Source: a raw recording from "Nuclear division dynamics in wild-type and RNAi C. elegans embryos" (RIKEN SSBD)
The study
A collection of 3D time-lapse recordings of early C. elegans embryos, either wild type (N2) or with one gene silenced by RNAi, made to measure nuclear division dynamics.

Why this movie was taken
It is one recording of many, and nobody chose it for what it shows, so it may be uneventful. It films one embryo after RNAi of sms-4 (F35G12.8); the collection has at least one other sms-4 recording and several wild-type ones. Imaging is label-free DIC: there is no fluorescent marker, and grey levels reflect optical relief, not the amount of any molecule. The six panels (3 across, 2 down) are six focal planes of the same embryo, 3.5 µm apart, in reading order, so a nucleus can pass from one panel to the next. Scale 0.158 µm per pixel. There are 180 frames, 40 s apart, from 0 to 119.3 min; time since fertilisation is not recorded. Anterior is not marked. Each frame was shrunk and divided by its median brightness, so overall brightness changes over time cannot be read. 27 frames are missing and appear black; these are gaps in the copy, not events.

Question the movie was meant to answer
When and where do nuclei divide in this sms-4 RNAi embryo, and does this differ from wild type?

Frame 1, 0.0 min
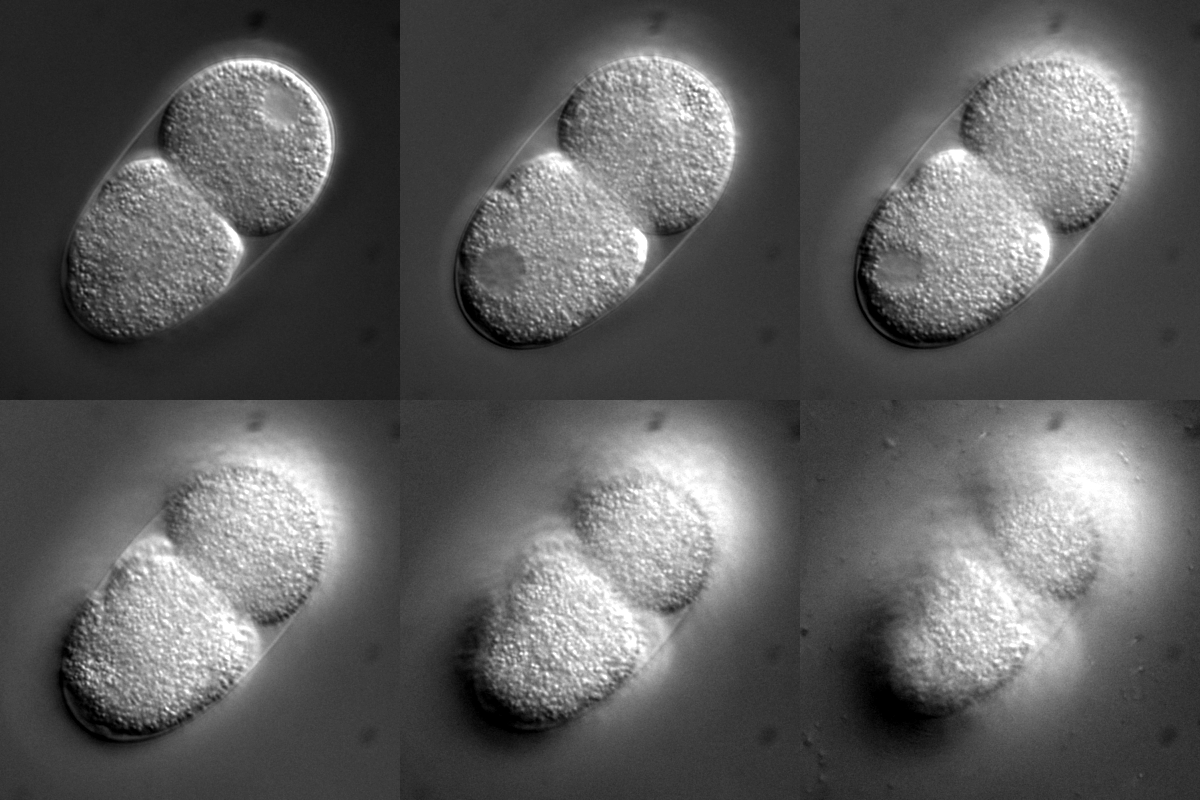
This is an early *C. elegans* embryo inside its eggshell. Yolk granules make the cytoplasm coarse in DIC, and nuclei exclude them, so they appear as smooth discs that vanish when the envelope breaks down and return after mitosis. Normally the oocyte and sperm pronuclei meet, and the zygote divides asymmetrically into a larger anterior AB and a smaller posterior P1, with AB dividing first. From memory, F35G12.8 is *smc-4*, so "sms-4" is probably a misspelling. SMC-4 is a condensin subunit, and in other work condensin loss leaves anaphase chromatin poorly resolved and bridged (PMC8714079). The film therefore asks whether nuclei still divide and separate on time.

The embryo now has one small interphase nucleus, about 5 to 7 µm wide, close to each pole, and a deep constriction at mid-length. I read this as a zygote at pseudocleavage, when actomyosin flow pinches the cortex before the pronuclei meet: such polar nuclei fit pronuclei, and one lobe has a shallow cortical notch, possibly anterior ruffling. A new two-cell embryo remains possible, because granules between the lobes look sparse enough to hide a membrane. If the furrow relaxes and the nuclei converge, this is one cell. Polarity and any RNAi effect cannot yet be judged.

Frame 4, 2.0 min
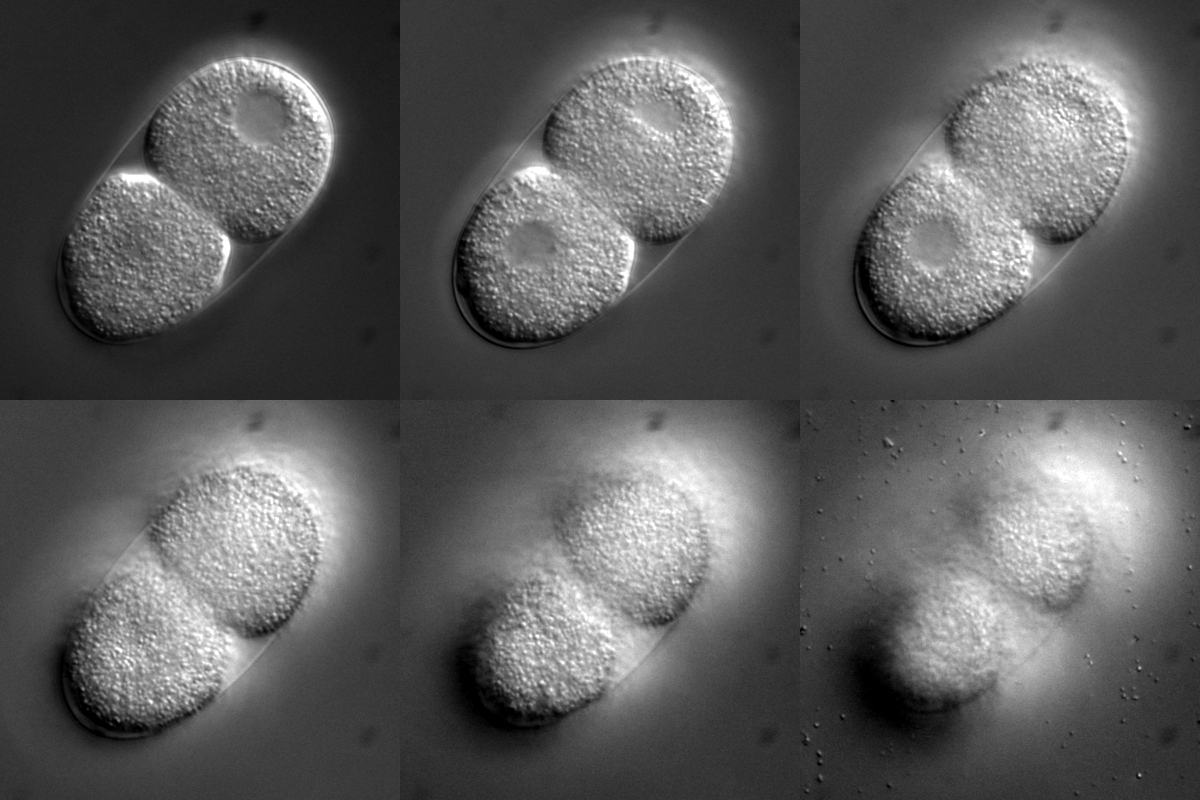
Each nucleus has left the cortex and moved toward the middle of its own lobe. It has also swollen, from about 5–7 µm to about 8.5 µm, as expected for a nucleus importing protein in interphase. The nucleus in the ruffled lobe travelled farther, roughly 6 µm against 4 µm. Dynein pulling along astral microtubules could drive such movement.

The furrow remains deep, so the embryo has not passed the test set earlier. However, the constriction has shifted about 2 µm toward the ruffled pole, and the smooth lobe has expanded in most focal planes while the other shrank and rounded. This suggests cytoplasm passing through an open neck, which favours a pseudocleaving zygote with an anterior cortical cap contracting. The ruffled lobe is then probably anterior, and its nucleus the oocyte pronucleus. Two newly separated daughters with re-forming, centring nuclei remain possible, because part of the embryo's depth is not imaged. No nuclear division has been seen, so an RNAi effect on division cannot yet be judged.

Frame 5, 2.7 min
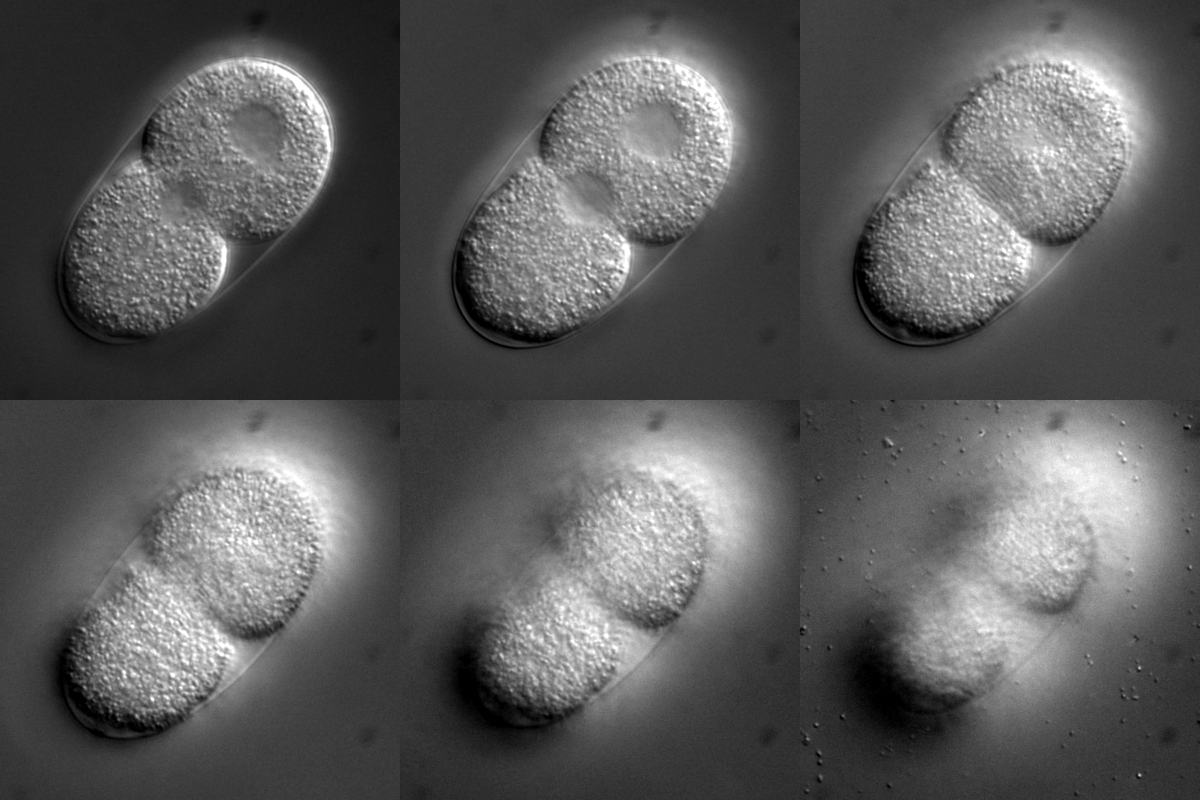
The nucleus in the ruffled lobe has shot toward its partner and now lies in the neck of the constriction, its outline spanning the plane between the two lobes. A nucleus could not sit there if a membrane divided them, so this is one pseudocleaving zygote, and the two-daughter reading can be dropped.

This nucleus covered about 12 µm in 40 s, while the other moved only about 3 µm inward, so the distance between their centres halved from roughly 29 to 14.5 µm. In other work, the oocyte pronucleus makes such a late dash once dynein on its envelope engages microtubules from the sperm centrosomes (PMC5838244). The fast nucleus is therefore very probably the oocyte pronucleus, making the ruffled end anterior. The furrow is still deep, yet it leaves enough room for the nucleus to enter.

Both nuclei keep clear outlines, so envelope breakdown has not begun. Migration looks normal so far, but condensin loss should show mainly at mitosis.

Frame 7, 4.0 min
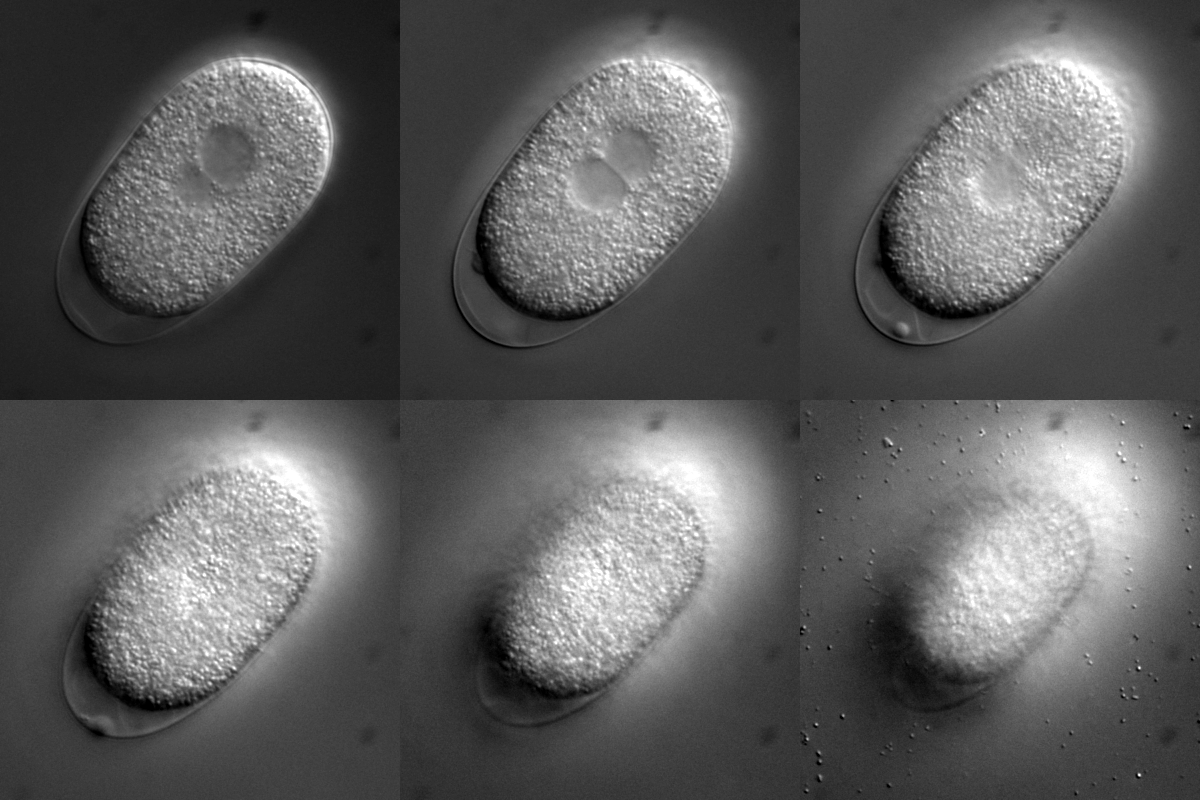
The two pronuclei have met, and the pseudocleavage furrow has relaxed completely. Their round outlines now abut slightly posterior to mid-cell, with centres about 7 µm apart in projection, against 14.5 µm before. This time the sperm pronucleus covered more of the gap, moving roughly 5 µm inward, while the oocyte pronucleus shifted about 3 µm. The sperm centrosomes probably hold the pair together and draw it toward the centre through dynein pulling on their microtubules; cytoplasm redistributing as the neck reopened may have helped.

The cell has become one smooth ellipsoid, presumably because cortical actomyosin tension fell. As the waist filled out, the presumed anterior end retreated several micrometres from the eggshell. A small sphere now exposed in that gap is probably a polar body; these are normally extruded at the anterior, so it supports that assignment.

Both envelopes remain intact, so mitosis has not visibly begun. Pronuclear meeting succeeded, but this says nothing yet about chromosome segregation.

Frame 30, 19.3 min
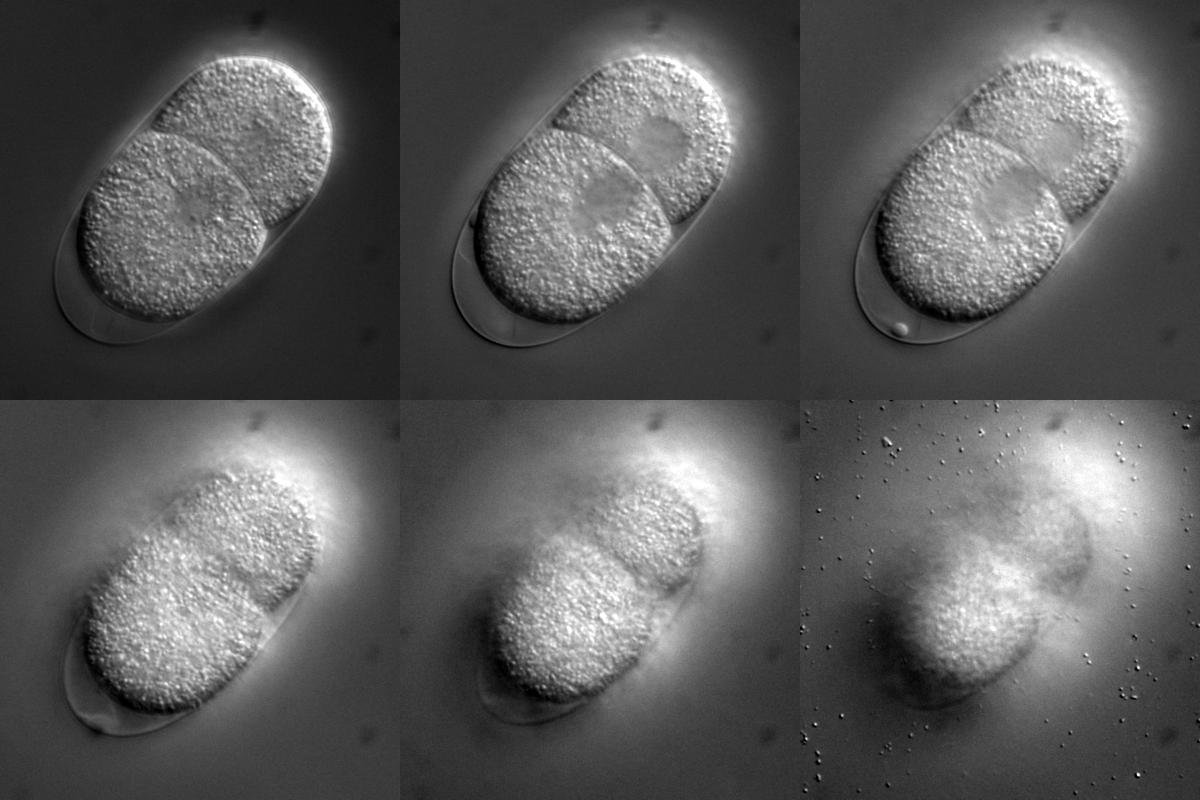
The zygote has gone through mitosis and divided, but its daughter nuclei have stayed beside the new boundary. The joined pronuclei centred, and both envelopes broke down by 6.7 min. By 10.0 min two granule-poor patches, probably centrosomes of an anaphase spindle, lay roughly 18 µm apart while a furrow cut in, first from one side. By 12.0 min a boundary separated a larger cell from a smaller one, which supports calling the large end AB and the small one P1, so polarity, spindle elongation and unequal cleavage still work.

The nuclei became distinct by 14.7 min as a pair flanking the boundary, about 9 µm apart. They are now still only about 11 µm apart, with AB's nucleus almost touching the membrane. In wild-type recordings the nuclei also appear near the boundary, 10–13 µm apart, but within about 2 min of furrowing, and they are drawn to about 21 µm apart some 5 min later. Here AB's clear patch lay near its centre at 12.0 min, well away from its nucleus, and probably marked the centrosome. Unresolved chromatin bridging probably held the DNA back, as expected for condensin loss, though DIC cannot show the bridge.

AB now bulges into P1 across a boundary that was nearly flat, perhaps reflecting higher AB cortical tension.

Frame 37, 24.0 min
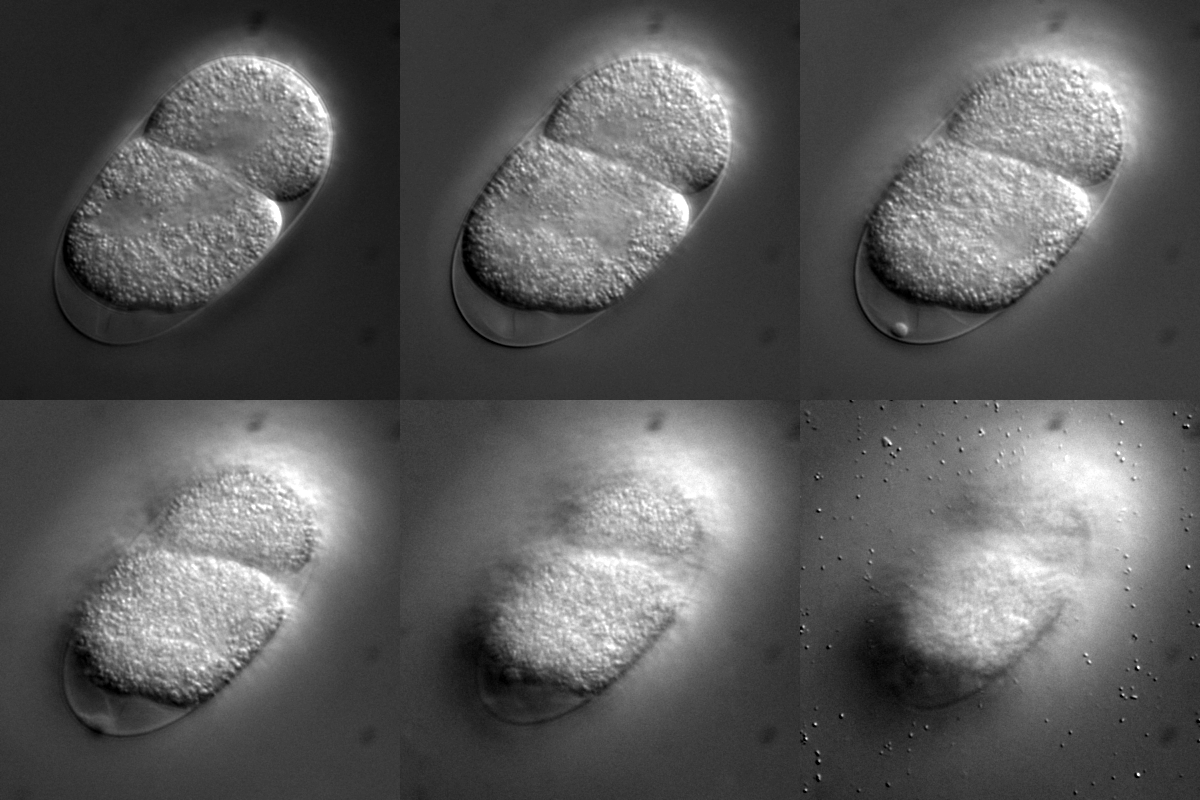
AB has entered mitosis ahead of P1 and now appears to be in anaphase, supporting the earlier assignment of the larger cell as AB. AB's nucleus lost its outline around 21.3 min and was gone by 22.7 min, while P1's nucleus was still present. P1's is now only a vague, elongated granule-poor zone, so its envelope is probably breaking down a couple of minutes after AB's, close to the usual lag.

Within the last 80 s AB lengthened from about 31 to 35 µm, obliquely across the embryo. Its granule-poor patches lie toward opposite ends and in different focal planes, probably marking the poles of a tilted, elongating spindle. Confined by the eggshell, the longer cell skews its boundary with P1. Wild-type AB also skews during anaphase.

The misplaced nucleus thus did not prevent mitotic entry or spindle spreading. No clear cleavage furrow is visible, and DIC cannot show whether AB's chromatin is separating.

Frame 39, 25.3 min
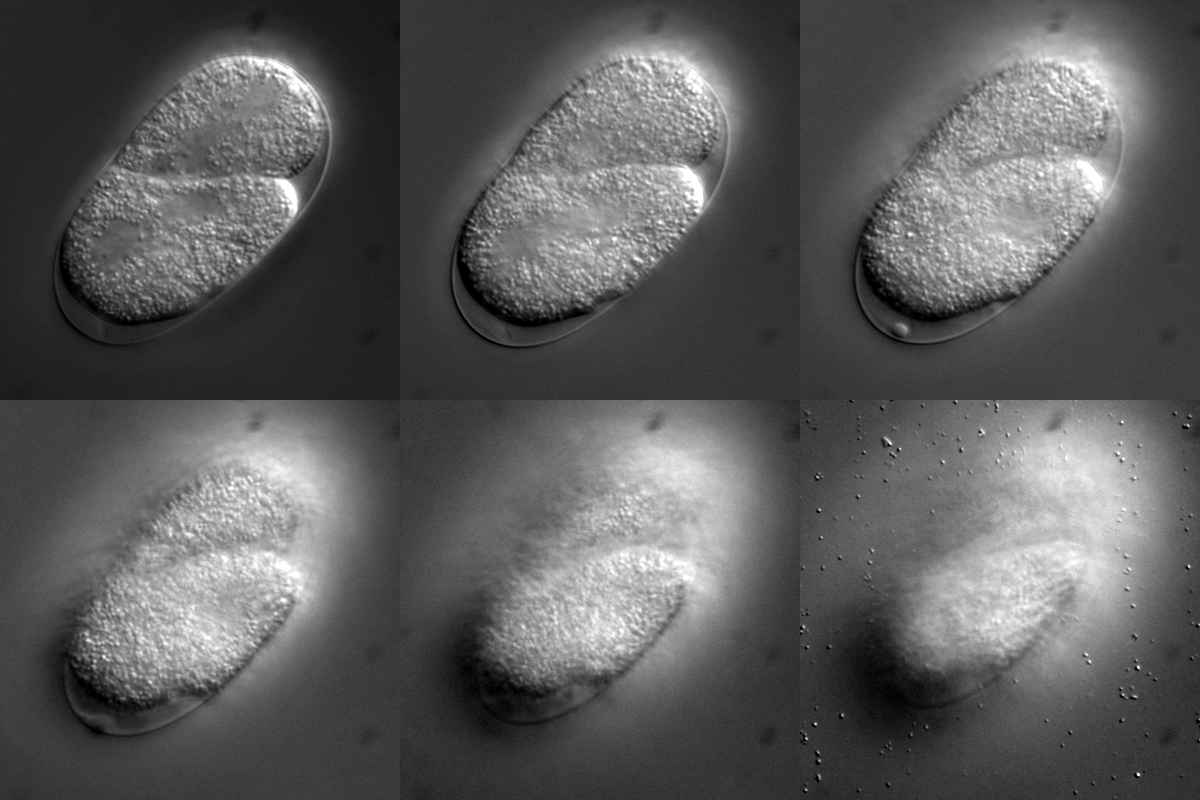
AB is still elongating in late anaphase and has begun to turn, carrying the embryo toward the skewed arrangement that precedes the four-cell stage. AB stretched from about 35 to 40 µm, and its contact with P1 rotated by roughly 20°, so that one end of AB advanced along the shell while P1 slid anteriorly down the opposite side. AB also filled part of the anterior gap. The rigid eggshell probably forces an elongating AB to slide past P1; cortical flow may add to the turn.

AB's granule-poor zone now forms an oblique band whose two ends lie in different focal planes, as expected for a tilted spindle. Shallow dents have appeared at its midpoint, on the free surface and facing P1, possibly a starting furrow.

P1's remaining clear zone is diffuse, with no nuclear outline, supporting envelope breakdown. Skewing resembles wild type, so spindle mechanics seem intact; chromatin separation will be tested by where AB's daughter nuclei re-form.

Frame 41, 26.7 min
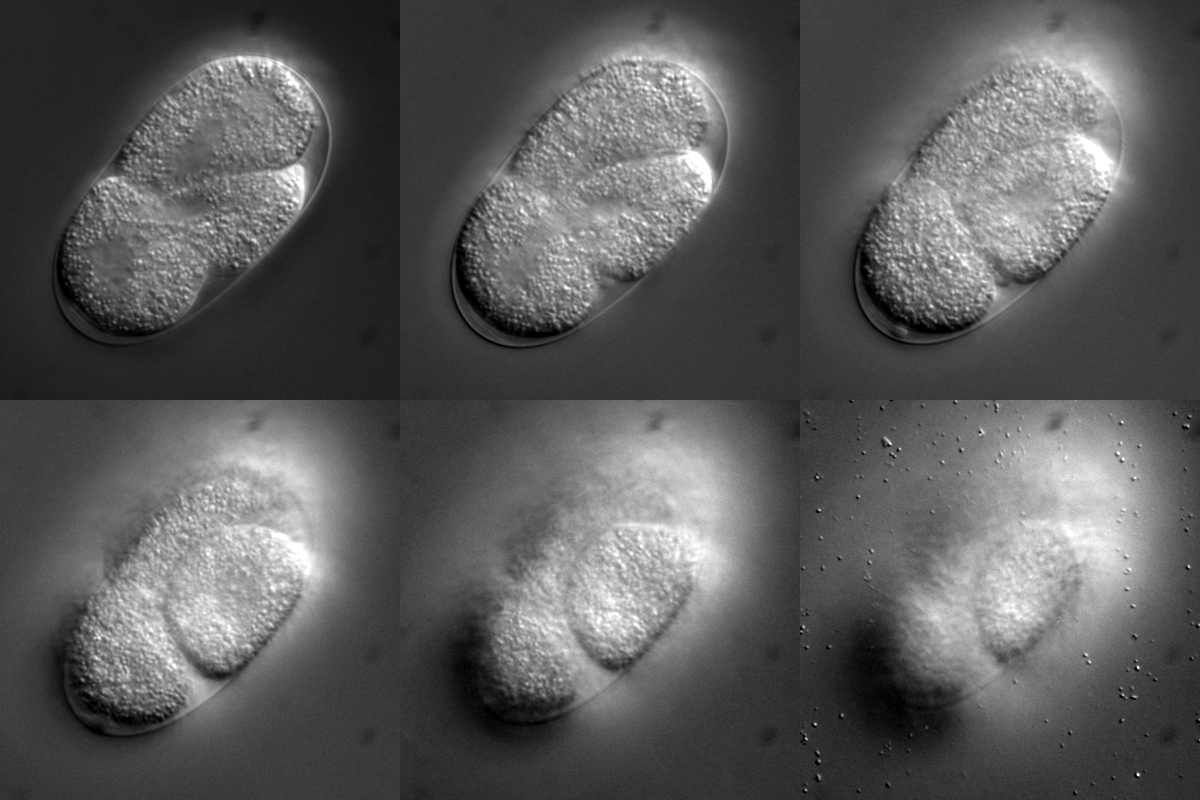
AB is now in cytokinesis, pinching into an anterior daughter, ABa, and a second daughter beside P1, ABp. The shallow dents of 80 s ago have become a deep cleft, confirming that they were the starting furrow. The furrow is advancing unevenly: in the deeper planes the halves look like separate rounded cells, while in the first two planes a broad cytoplasmic neck still joins them. The contractile ring is probably closing faster on one side; one-sided closure is also known in normal embryos. ABa has spread into the anterior gap, and ABp is wedged against P1 and the shell.

A granule-poor band crosses the remaining neck. It may be the spindle midzone, but it could also hide lagging chromatin; DIC cannot tell these apart. No daughter nucleus has a clear outline yet, so ingression does not show successful segregation.

P1 remains undivided, with a diffuse clear zone and no nuclear outline, consistent with mitosis lagging AB's.

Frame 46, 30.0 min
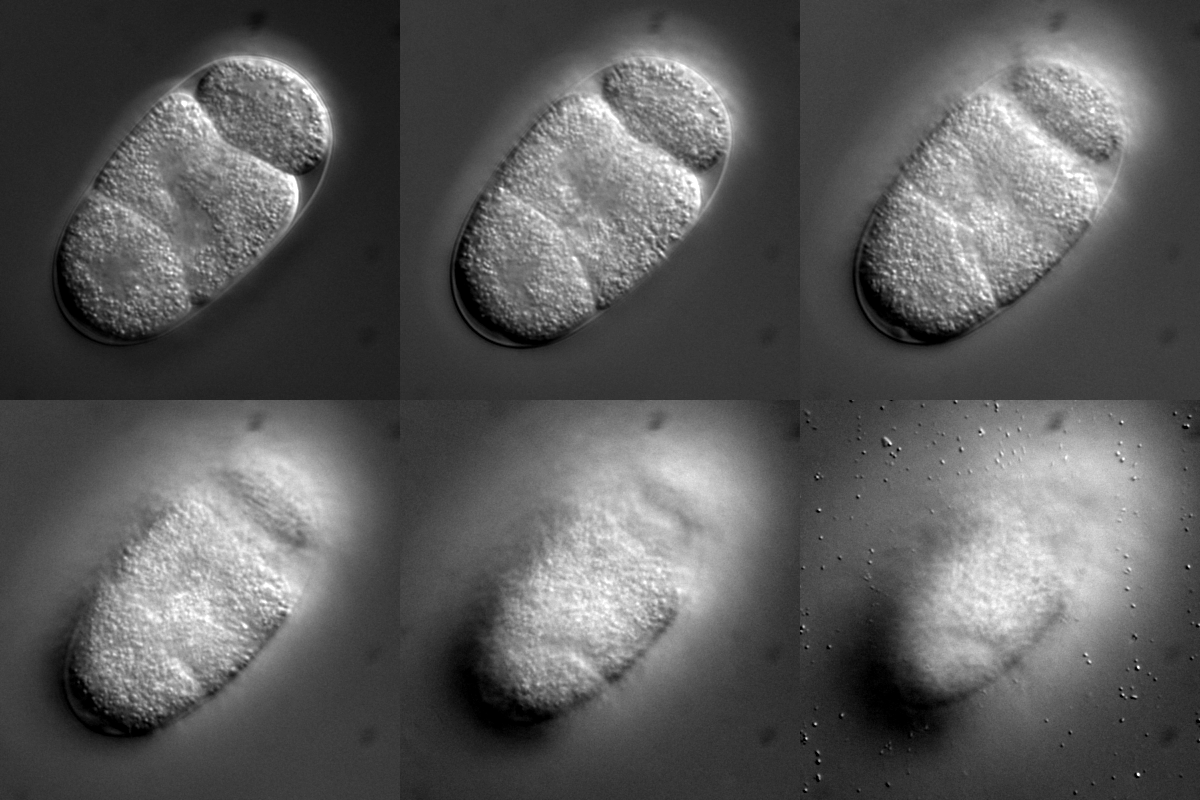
P1 has now divided too, so the embryo has four cell bodies and the AB-before-P1 order has held. AB's furrow finished first: by 28.0 min the neck had closed in the first two planes. P1 was still continuous in the first plane but already notched deeper down; by 28.7 min a sharp cleft separated a smaller, rounded posterior cell, P2, from EMS. P1's furrow thus trails AB's by roughly 2 min, close to the normal lag, and the unequal split suggests that P1 polarity persists.

The cells are now settling against one another. ABa broadens its contact with its neighbours, while ABp and EMS lie side by side on opposite flanks between ABa and P2, the usual four-cell diamond. Their mutual boundary, distinct at 28.0 min, has become hard to trace, probably because it lies oblique to the focal planes, though fusion cannot be excluded.

ABa and the ABp–EMS region contain only diffuse granule-poor patches, without crisp nuclear outlines. Cytokinesis has advanced, but chromatin separation remains untested.

